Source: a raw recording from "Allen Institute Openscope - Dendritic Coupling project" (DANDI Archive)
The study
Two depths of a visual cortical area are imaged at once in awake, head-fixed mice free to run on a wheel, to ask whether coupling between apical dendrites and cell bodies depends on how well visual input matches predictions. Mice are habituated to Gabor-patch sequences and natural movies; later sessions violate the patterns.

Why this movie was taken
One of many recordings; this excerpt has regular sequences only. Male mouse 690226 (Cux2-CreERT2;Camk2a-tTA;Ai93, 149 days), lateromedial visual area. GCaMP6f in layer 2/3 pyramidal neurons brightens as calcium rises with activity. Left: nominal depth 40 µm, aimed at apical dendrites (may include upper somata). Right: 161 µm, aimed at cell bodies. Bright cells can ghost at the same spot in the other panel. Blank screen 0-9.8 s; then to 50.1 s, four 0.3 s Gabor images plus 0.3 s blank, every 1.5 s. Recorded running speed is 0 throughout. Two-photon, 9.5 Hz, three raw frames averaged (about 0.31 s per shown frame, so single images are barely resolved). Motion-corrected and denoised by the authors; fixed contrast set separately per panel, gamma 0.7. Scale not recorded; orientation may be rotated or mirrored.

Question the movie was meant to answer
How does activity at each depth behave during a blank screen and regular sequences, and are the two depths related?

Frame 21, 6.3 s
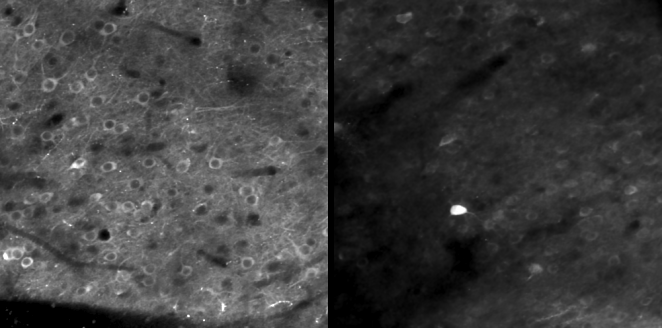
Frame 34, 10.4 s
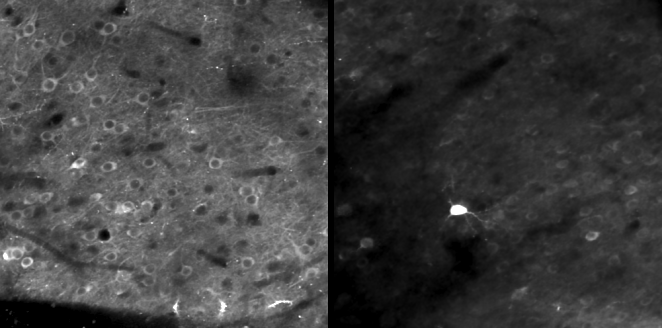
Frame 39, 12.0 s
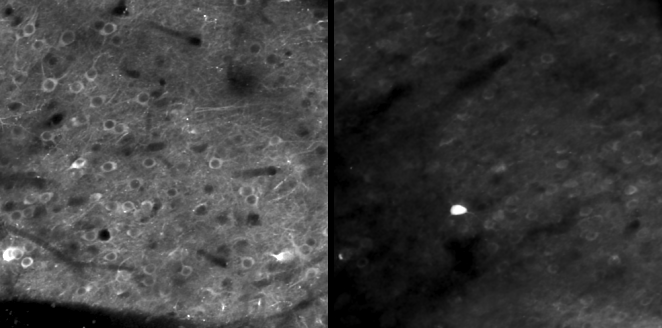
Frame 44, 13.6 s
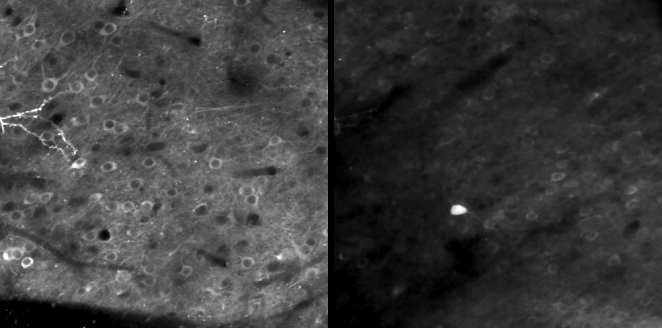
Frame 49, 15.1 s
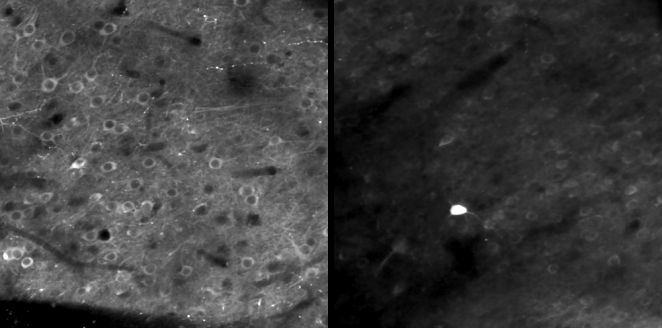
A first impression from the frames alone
A deep punctum seems to brighten with a shallow beaded fibre: possibly one axon seen at both depths. Seen in the frames: the deep punctum is conspicuous at 2.8, 15.1-17.0, 35.6 and 41.3 s and faint or absent near 6.3, 9.8 and 12.0 s. The shallow beads are lit at about 2-4, 15-18.6, 35.6 and around 41-42 s. The notes do not mention the punctum. The two lie at different lateral positions, so a direct ghost of the visible beads does not explain it. Established: boutons of one axon tend to be active together because spikes reach most of them. Inference: this could be one axon, or co-active axons, crossing both planes. It would be the rare case here where a link between depths might be structural, although axonal rather than dendrite-to-soma. A shallow bouton directly above the punctum could still ghost into the deep panel.

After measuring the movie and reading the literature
One axon's boutons flash together at two depths
In one mouse, a tiny deep dot in visual cortex flashes in step with a beaded nerve fibre nominally about 120 micrometres nearer the surface, probably because both belong to one branching axon, and the same deep dot flashes with shallow dots in all three recordings of that mouse, spread over 26 days.

What cannot be shown first: no z-stack, tracing or raw two-plane unmixing is available, so continuity of the axon is inferred, and everything comes from one mouse.

A deep dot tracks a beaded shallow fibre at r=0.95 and zero lag; the best wrong shift gives 0.30. With peaks found independently in each trace, 12 of 14 dot peaks and 12 of 13 fibre peaks match within a frame, against 3.4 by chance and 8 at most. The match holds without the four largest events, and in blank and Gabors alike. Tissue directly above the dot does not follow it (r=-0.24), so it is not a ghost; one other deep spot, under the brightest bead, is a ghost.

A seed map from the dot lights the fibre, scattered shallow puncta and scattered deep puncta. Of 600 detections, 33 follow it in every subset of time blocks (worst-case r>0.6; next 0.22). That gap narrows to 0.58 against 0.40 after drift removal and is lost on frame differences, where the weakest members are noisy.

The dot is co-active across planes in 3 of 3 sessions of this mouse. Six days earlier 8 of 14 deep and 9 of 18 in-field shallow members recur in place, under one expected by chance; the rest do not. Twenty days later, without denoising, six deep spots recur and two shallow puncta join, but no fibre, perhaps because the shallow plane was set higher.

The first reader called such a link rare. It is not: 291 of 89,310 other cross-plane pairs pass the same score, and inspected examples have distinct many-event trains; one such set recurs six days earlier. Either several arbors span both planes, or tight ensembles mimic arbors. This is the main reason I hold one axon at about 87%, not higher, with co-firing axons at about 10%. No imaged soma fits, so the origin is open.

Processing: averaging three frames blurs timing and raises correlations, and hides lags under about 0.3 s; it cannot place matching events in two planes. Denoising is excluded by the 169-day movie only. Fifty-second excerpts invite chance matches, which the shift and other-recording controls bound. No depth projection was made, and display scaling did not saturate the dot.

Grouping boutons by correlation, and tying groups to reconstructed arbors, is established (PMC8572142; PMC5974322). What remains is a case: putative boutons of one cortical axon at two simultaneous depths, found again over 26 days, and a warning that cross-depth coupling here can be axonal.

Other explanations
(1) Several axons firing together: about 10%. For it: other tight cross-plane groups exist in the same movie, up to 0.83 even on frame differences, so correlation alone does not prove one axon unless those too are single arbors; 0.3 s frames hide timing differences. Against: those groups have different event trains (traces); no 1.5 s locking; r unchanged in blank; persistence over 3 sessions. (2) Plane crosstalk: about 1%. Shallow pixel over the punctum flat; bead-to-deep slopes -0.011 to 0.014, r -0.11 to 0.37. Deep spot (217,68), under the brightest bead (r=0.94), is a ghost; it is not counted. (3) Displaced ghost: <1%; the deep layout is not a shifted copy of the shallow line, and on day 169 the shallow layout differed while much of the deep layout stayed. (4) Motion or brightness: <1%; neighbouring cells and fibres do not follow. (5) Denoising: <1%; day 169 is not denoised. (6) Dendrite-to-soma link: about 1%; beaded, no matching soma.

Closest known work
Nearest: PMC8572142 (opened at passages): V1 thalamocortical boutons at 50-400 um, some at 5 depths at once; boutons grouped into axons by correlated activity with non-overlapping within- and between-cluster values, and functional segments matched to reconstructed arbors. Same logic. Differs: clustering done per plane, thalamic axons. Left as new: one cortical axon's putative boutons grouped across two simultaneously imaged depths and found again over 26 days. PMC5974322 (opened at passages): seed-pixel maps link boutons up to about 1 mm apart to one putative axon; same method, one depth, thalamocortical. PMC12488484 (passages): boutons of one corticostriatal axon mostly share transients but can differ. PMC12121936 (passages): toolbox grouping subcellular regions of one cell. PMC10192216 (passages), PMC8595604, PMC8918919: nothing closer in the passages seen.

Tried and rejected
Pairwise r as proof: rejected; 358 cross-plane pairs outside the group exceed 0.8. I first put these down to shared single events or drift; a check shows that is wrong for several. At least three other sets share many events: shallow (186,249),(110,214) with deep (17,168),(316,156),(236,152); shallow (46,285) with deep (275,146); shallow (151,223) with the bright deep neuron's territory (r=0.85 with that cell), possibly its own neurite. Another shallow set with deep (286,104) scores 0.59-0.63 here and recurs on day 143 at (293,92) with 0.84-0.90 for 5 of 6 spots tried (the sixth mapped to a wrong spot, -0.28). These are leads: ghosts and neurites were not sorted out one by one. Of the 33 frame-difference pairs only 5 have both members following the bright neuron. Parent soma: none found. Stimulus locking: none. Bouton loss between days: not interpreted, as depth and tilt differ. Cluster search in other mice: mixed clusters, no conclusion.

